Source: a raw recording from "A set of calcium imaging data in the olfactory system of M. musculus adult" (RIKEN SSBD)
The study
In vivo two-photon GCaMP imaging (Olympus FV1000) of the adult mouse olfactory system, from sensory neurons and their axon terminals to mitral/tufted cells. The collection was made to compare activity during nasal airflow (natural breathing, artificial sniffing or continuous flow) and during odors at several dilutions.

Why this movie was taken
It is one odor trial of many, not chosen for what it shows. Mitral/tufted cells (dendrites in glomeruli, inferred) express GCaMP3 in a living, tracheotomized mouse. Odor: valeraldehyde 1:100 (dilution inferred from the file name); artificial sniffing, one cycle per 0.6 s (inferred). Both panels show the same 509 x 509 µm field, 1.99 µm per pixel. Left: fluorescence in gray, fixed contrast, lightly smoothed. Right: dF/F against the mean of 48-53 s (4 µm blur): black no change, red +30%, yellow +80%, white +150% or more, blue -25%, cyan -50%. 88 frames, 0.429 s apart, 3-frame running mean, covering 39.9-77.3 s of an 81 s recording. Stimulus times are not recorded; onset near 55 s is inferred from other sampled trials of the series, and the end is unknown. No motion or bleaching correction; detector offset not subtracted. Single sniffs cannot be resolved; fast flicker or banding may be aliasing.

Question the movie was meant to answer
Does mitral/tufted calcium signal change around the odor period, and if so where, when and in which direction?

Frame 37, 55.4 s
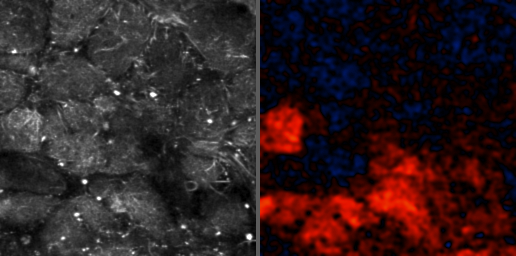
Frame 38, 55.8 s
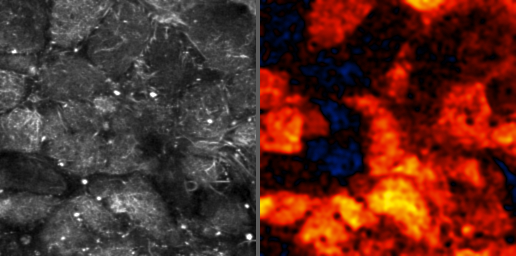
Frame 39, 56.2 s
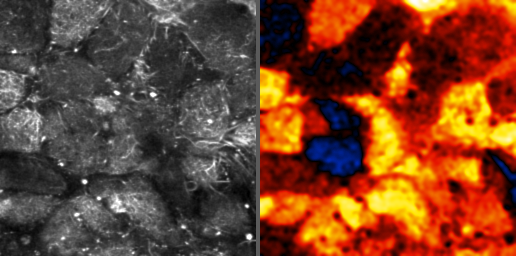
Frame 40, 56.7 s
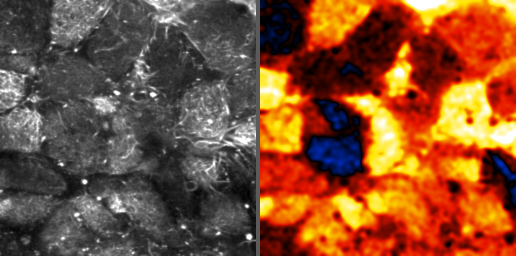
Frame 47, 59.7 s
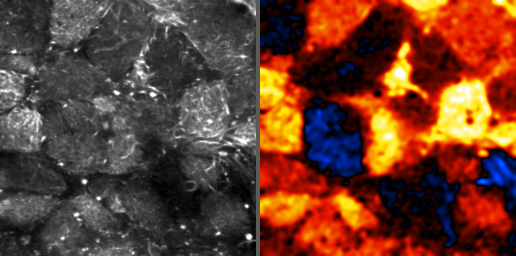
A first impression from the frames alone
One odor pulse gives four phases in one glomerulus: fast excitation, collapse, undershoot, then a long reactivation after likely offset. Frames: the glomerulus is among the first excited (55.4 s), peaks near 78% at 56.2 s, is near reference by 58.8 s and about 8-10% low until about 67 s. It reactivates from 68.3 s to about 50%, holds until about 73 s, then fades. The bright tuft decays later after onset and follows only weakly in the after-response, so the late oblique patch does not fully match the early dome. Earlier notes report the same sequence in two other trials, with a smaller reactivation. Known: GCaMP3 decay cannot produce a new rise. Inference: overdriven sensory neurons may go silent at high concentration and resume as odor washes out. Alternatives are post-inhibitory rebound, or separate ON and OFF cell groups sharing the glomerulus. Overdrive alone does not require the undershoot, and rebound alone does not explain the early collapse.

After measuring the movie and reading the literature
One glomerulus fires, goes quiet, then refires
In all three trials of a strong smell in one mouse, one relay unit of the smell centre fired briefly, fell slightly below its resting level while much of the surrounding field stayed active, and then fired again for several seconds, starting just as other units shut off; why it does so was not tested.

The cause was not tested: no lower dilution, sensory-terminal recording or stimulus trace was available. What follows concerns one glomerulus, in 3 of 3 trials, in one animal.

A glomerulus pools the output dendrites of cells fed by one receptor type, so its calcium signal should report how that channel follows an odor pulse. One glomerulus below the centre does not simply follow it. At about 55.4 s it is among the first to respond, peaks at 56.2 s and loses half its signal within about 0.8 s. It sinks 9-12% below rest while much of the field stays excited, and is re-excited from about 68 s, reaching +72% here and +43 to +44% in the other trials. The rise starts as the right-hand glomerulus begins to fall, which ties it to the likely offset. Stable puncta, sub-pixel shifts and opposite-signed neighbours exclude motion, focus and display effects; three-frame averaging blurs timing by about 0.4 s but cannot create a rise of seconds. Out-of-focus light could alter the small undershoot.

The reader's early dome merges this glomerulus with a neighbour that collapses but never refires. Of 18 tiles that collapsed in all trials, 9 refired, all mostly inside this glomerulus. Within its core 96-97% of pixels show every phase, so separate ON and OFF halves are excluded. Early-late correlation is 0.59, below the within-phase 0.95 and 0.84, so mixed ON and OFF dendrites remain possible. The bright tuft lags by about a second; its weakness appears in only 1 of 3 trials.

Simple rebound is weakened: the largest rebound followed the smallest undershoot, and regions suppressed elsewhere mostly stay below rest. Overdrive of a sensitive input that resumes as odor clears fits slightly better, because rebound is larger where the right-hand glomerulus lingers less. This is weak evidence: three trials, 30 of 45 lingering tiles in the expected order, 10 of 45 in the opposite one, and some excited regions do not linger at all. Selective release from inhibition is a serious rival.

The source's text was unavailable, and its Figure S4A-B may plot these trials. The nearest paper opened, PMC13066794, reports post-odor excitation in mouse glomeruli but describes ON and OFF sets as nearly mutually exclusive. What is left as new is both, with a collapse between, in one glomerulus. Papers on peripheral adaptation were not open. I read this as a clear, repeatable new case of a known kind.

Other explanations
1. Post-inhibitory rebound or release from lateral inhibition at offset (about 33%). For: rise within about 0.5 s of other units' fall, after an undershoot. Against: no scaling with undershoot (minimum -14, -14, -12% gives +43, +44, +72%); outside the glomerulus only 4-11% of pixels suppressed during odor rise above +10% afterwards, mean -11 to -20%. Release from one particular partner is not excluded.
2. Separate ON and OFF mitral/tufted cells sharing the glomerulus (about 14%). Spatially separate halves are excluded (96-97% of core pixels show every phase). Finely mixed dendrites are not: 2 µm pixels blur them, and early-late r 0.59 is below the within-phase values, which counts for this rival.
3. Airflow or mechanosensory change at valve switching, or centrifugal feedback (about 7%). Not testable without stimulus traces.
4. Motion, focus, bleaching, averaging or display artefact, or GCaMP decay (about 1%). The 3-frame mean can blur timing by about 0.4 s and smooth peaks but cannot make a rise lasting several seconds. The movie is a single plane, so light from above or below can add a few percent, which matters for the small undershoot, not for the +43 to +72% rise. The 48-53 s reference could shift zero, but the core at 40-44 s is within about 2% of it. The excerpt ends at 77.3 s, so full return is not seen. Repetition, stable puncta and opposite-signed neighbours exclude the rest.

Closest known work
- Nearest, PMC13066794 (opened): mouse mitral/tufted glomerular calcium imaging. Same: excitation after odor offset, and rebound after suppression during odor. Differs: ON and OFF ensembles described as nearly mutually exclusive and anticorrelated. Left as new: one glomerulus carrying onset excitation, collapse below rest and re-excitation within one pulse. That paper argues sensory inhibition cannot be the sole cause, which counts against a purely peripheral account.
- PMC8059884 (opened): transient and biphasic glutamate input to mitral/tufted cells (biphasic in 3.5% of pairs), suppression usually inherited from input. No post-odor re-excitation in the passages read.
- PMC11908152 (opened): non-monotonic concentration responses, more in sensitive glomeruli, attributed to inhibition and stated not to be rapid adaptation. Not this time course.
- PMC7198493 (opened): depolarization silencing in receptor neurons lacking OMP; wild type fired stably, which weakens it as support.
- PMC3578271 (opened): offset responses in juxtaglomerular neurons, another cell class.
- PMC6397952 (opened): mitral/tufted cells selective for concentration decrease.
- PMC8474650 (opened): mitral/tufted adaptation to repeated pulses.
- PMC12236928 (opened): early versus late output across concentrations; not this sequence.
- Lecoq 2009 (PMC6666444), PMC2269541 and PMC3098702, on peripheral adaptation, were not open: leads only, and any could contain the pattern.

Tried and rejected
- Early and late responses in different territories: rejected; the dome is two adjacent units with different after-responses.
- Tuft follows only weakly: 1 of 3 trials; only its roughly 1 s lag repeats.
- Generic rebound from suppression: suppressed regions elsewhere mostly stay low.
- Every collapsing region refires: rejected, 9 of 18 tiles.
- Lingering signal as a clean odor clearance gauge: weakened, 30 of 45 tiles for and 10 of 45 opposite.
- Global optical change at offset: puncta stable, neighbours move oppositely.
- Other dip-then-rise regions: a lower-left glomerulus dips at offset then partly recovers in all trials, but from sustained activity; a left-centre patch rises weakly after mild excitation and suppression. The second is a possible small relative, so the shape may not be unique to one unit.
- First version of the onset test crashed, replaced by a check. One search was refused as over quota.

